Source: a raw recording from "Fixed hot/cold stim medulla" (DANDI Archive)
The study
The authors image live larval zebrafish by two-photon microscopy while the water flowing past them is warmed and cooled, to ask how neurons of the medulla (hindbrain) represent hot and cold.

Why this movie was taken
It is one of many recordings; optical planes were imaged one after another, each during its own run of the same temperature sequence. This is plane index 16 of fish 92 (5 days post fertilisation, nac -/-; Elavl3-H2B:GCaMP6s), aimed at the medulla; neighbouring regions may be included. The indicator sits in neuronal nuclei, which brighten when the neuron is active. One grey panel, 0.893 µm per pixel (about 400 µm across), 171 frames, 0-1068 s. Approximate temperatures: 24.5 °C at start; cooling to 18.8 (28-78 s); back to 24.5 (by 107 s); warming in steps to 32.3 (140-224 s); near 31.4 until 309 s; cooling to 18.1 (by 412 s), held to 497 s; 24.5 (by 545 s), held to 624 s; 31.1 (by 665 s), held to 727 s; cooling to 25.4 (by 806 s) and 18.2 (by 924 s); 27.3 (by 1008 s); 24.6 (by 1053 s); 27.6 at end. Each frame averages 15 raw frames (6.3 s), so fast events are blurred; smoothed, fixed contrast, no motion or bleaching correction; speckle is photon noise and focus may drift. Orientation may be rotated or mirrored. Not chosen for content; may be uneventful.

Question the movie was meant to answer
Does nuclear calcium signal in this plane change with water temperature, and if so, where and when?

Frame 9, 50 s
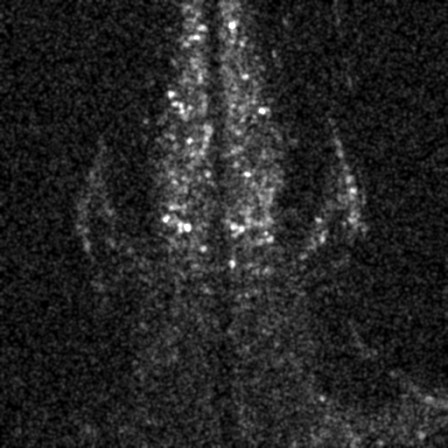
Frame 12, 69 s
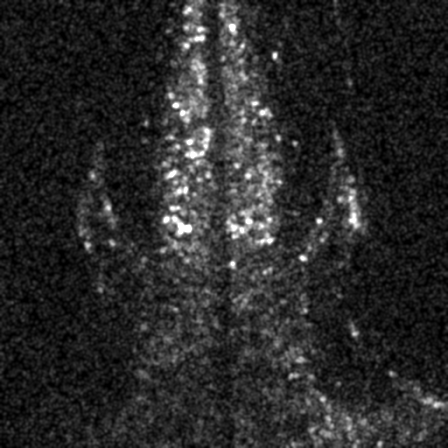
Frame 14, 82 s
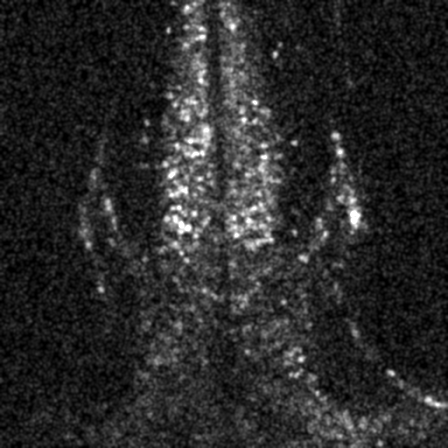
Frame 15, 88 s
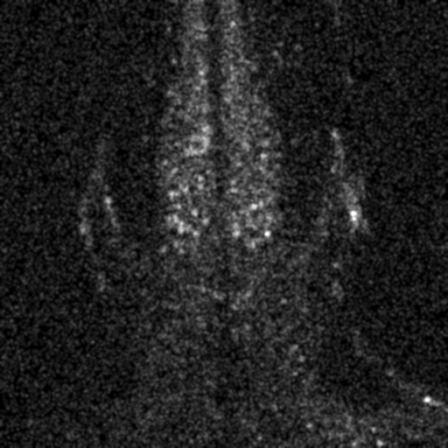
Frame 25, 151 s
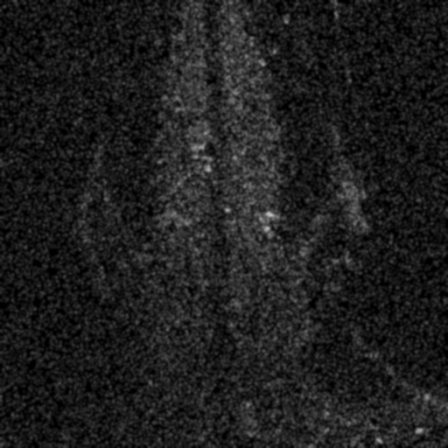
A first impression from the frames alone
Broad recruitment switches on steeply near 21-22 °C in all three large coolings. Seen: many nuclei brighten within one to three frames at about 50, 390 and 898-911 s, although the coolings start from 24.5 °C, about 31 °C and a plateau near 24-25 °C and have different histories. Inference: such a narrow onset range suggests an absolute cold threshold across much of this medulla plane (a shared sensory input, an arousal switch or a motor state) rather than graded coding by each neuron. A focus jump at the same time could sharpen the step. The small final cooling to 24.6 °C recruits no broad population, which agrees with a threshold.

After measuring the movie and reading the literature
Cold wakes many hindbrain cells, then response fades
Each time the water cooled below about 22 °C, many hindbrain neurons in this young zebrafish lit up, partly in sudden jumps, but most faded while the water stayed cold, so the response is not a simple switch that stays on below a fixed temperature.

What could not be tested comes first: there is no tail record, no depth reference and no varied ramp rate, so the cause of the response is unknown. In addition, models with adaptation did not consistently beat a plain temperature sigmoid when predicting the third cooling.

Cooling does recruit a broad bilateral hindbrain population in this plane, partly abruptly. Of 198 nuclei that respond in all three coolings, 29, 29 and 22 % rise from one 6.3 s frame to the next at 22.0, 21.0 and 20.9 °C, while at most 1 % fall. Field movement is smooth and pixel changes are almost all upward, so a focus jump is a poor explanation for the steps. Frame averaging can blur but not create a simultaneous rise across nuclei; it does hide whether the steps are brief events. The steps are only the beginning: most recruitment follows at 21-19 °C.

The threshold idea is half right. The size of the fall does not set onset: cooling 2 had fallen about 10 °C before its step, the others 2.5-3.5 °C, and falls ending above 24 °C recruited no broad population. But a switch set by absolute temperature should stay on in the cold. Instead, 984 of 1128 nuclei in five planes are dimmer at the end of the 18 °C hold, 763 of them by more than half. Slow depth drift may contribute, since the field creeps by about a pixel during the hold.

Nor is onset shared closely by individual nuclei. Only 51 of 159 measurable nuclei in this plane begin within 1 °C in all three coolings, and smaller fractions do in three of the four other planes, with 5 of 19 in the last. At the same 21.5-23 °C, 724 of 1128 nuclei are brighter in cooling 2, which starts warm, than in both others. In the main plane the difference from cooling 1 is not significant there, and each starting condition occurs in a fixed order, so history, order and depth of cooling cannot be separated. My earlier estimate of a 2-5 °C onset shift was biased and is withdrawn; medians differ by about 0-1.7 °C.

Frames 9 and 144 recruit overlapping nuclei (31 versus 12.4 expected), but this appears in none of the four other planes.

Cold recruitment repeats in 4 of 5 other movies, from two fish in all; fish 76 was dominated by large surges. I infer a nonlinear, adapting cold drive. Cooling-evoked hindbrain calcium in larvae is already published for cooling to 11 °C, where the signal stayed elevated and energy failure was suggested (PMC8996001). The finding is thus a milder, fading case of a known kind.

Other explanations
1. Focus or field shift. For: the field moves with temperature, including about 0.5-1.4 px during the 18 °C hold, and published cooling drifted in z. Against, for the steps: smooth displacement, rises far outnumber falls. About 5 % for the steps; about 15 % that slow z drift causes much of the fading during the hold, which no depth reference can settle.
2. Direct effect of cold on pumps or calcium handling, as PMC8996001 proposes. For: broad, bilateral, repeatable. Against: most cells fade in held cold, whereas the published surge stayed elevated. About 15 %.
3. Movement or arousal makes the steps. For: synchronous steps with dips; shared cells in coolings 1 and 3. Against: the sharing is absent in 4 of 4 other planes; left and right move together. Cannot be tested; about 40 % for the steps only.
4. Graded, diverse coding by individual neurons. For: only 51 of 159 nuclei keep onset within 1 °C, fewer in other planes; per-nucleus 20-80 % rises of 1.9-3.2 °C. Against: 22-51 % step in one frame. Coexists with the shared drive.
5. Absolute threshold without adaptation. For: held-out prediction equal to adapting models. Against: fading at constant 18 °C and hysteresis. About 10 %.
6. Cooling rate alone. Worst model in every plane fitted, held-out R2 0.33-0.44. About 3 %.
7. GCaMP brightness changing with temperature: against, hysteresis and fading. About 2 %.
8. Flow or valve disturbance 23-28 s before each cooling ends: other runs with the same sequence do not all step. About 5 % for the steps.

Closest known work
Nearest: PMC8996001 (passages opened): larval zebrafish, nuclear GCaMP6s, two-photon, gradual cooling to 11 °C. Calcium rises in pretectum and hindbrain (hindbrain mean onset 32 s), onset variable across neurons, returning on rewarming. Same: broad hindbrain calcium rise on cooling. Differs: cooling only to 18 °C here, fading during held cold, three coolings from different starts; that paper suggests energy failure or spreading depolarisation. Left as new: the fading at 18 °C and the comparison of starting temperatures.

PMC13171105 (passages opened): mouse cold-selective lamina I projection neurons driven by Trpm8 afferents; a cold pathway in another species.

PMC10611468 (opened): thermosensory thalamus review; no match for zebrafish or hindbrain.

PMC13121368 (passages opened): acoustic mapping; cites Palieri et al. 2024 on preoptic control of temperature navigation in zebrafish (primary paper not read).

PMC13742151 (search abstract only): cold-responsive parabrachial neurons in mouse.

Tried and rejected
My first estimate that nuclei switch on 2-5 °C warmer in cooling 2 is withdrawn: it used the first crossing in a longer, wider window, which favours early crossings. Using the last rise below 24.2 °C, the medians differ by about 0-1.7 °C. The claim that adapting models are better is limited to the in-sample fit. The repeated cell group in coolings 1 and 3 does not generalise beyond the main plane. Focus jump as cause of the sudden steps: rejected. Left-right alternation: not seen. Rate alone: rejected. The first registration failed on a library argument. Checks (wrong id) and 33 returned nothing relevant.

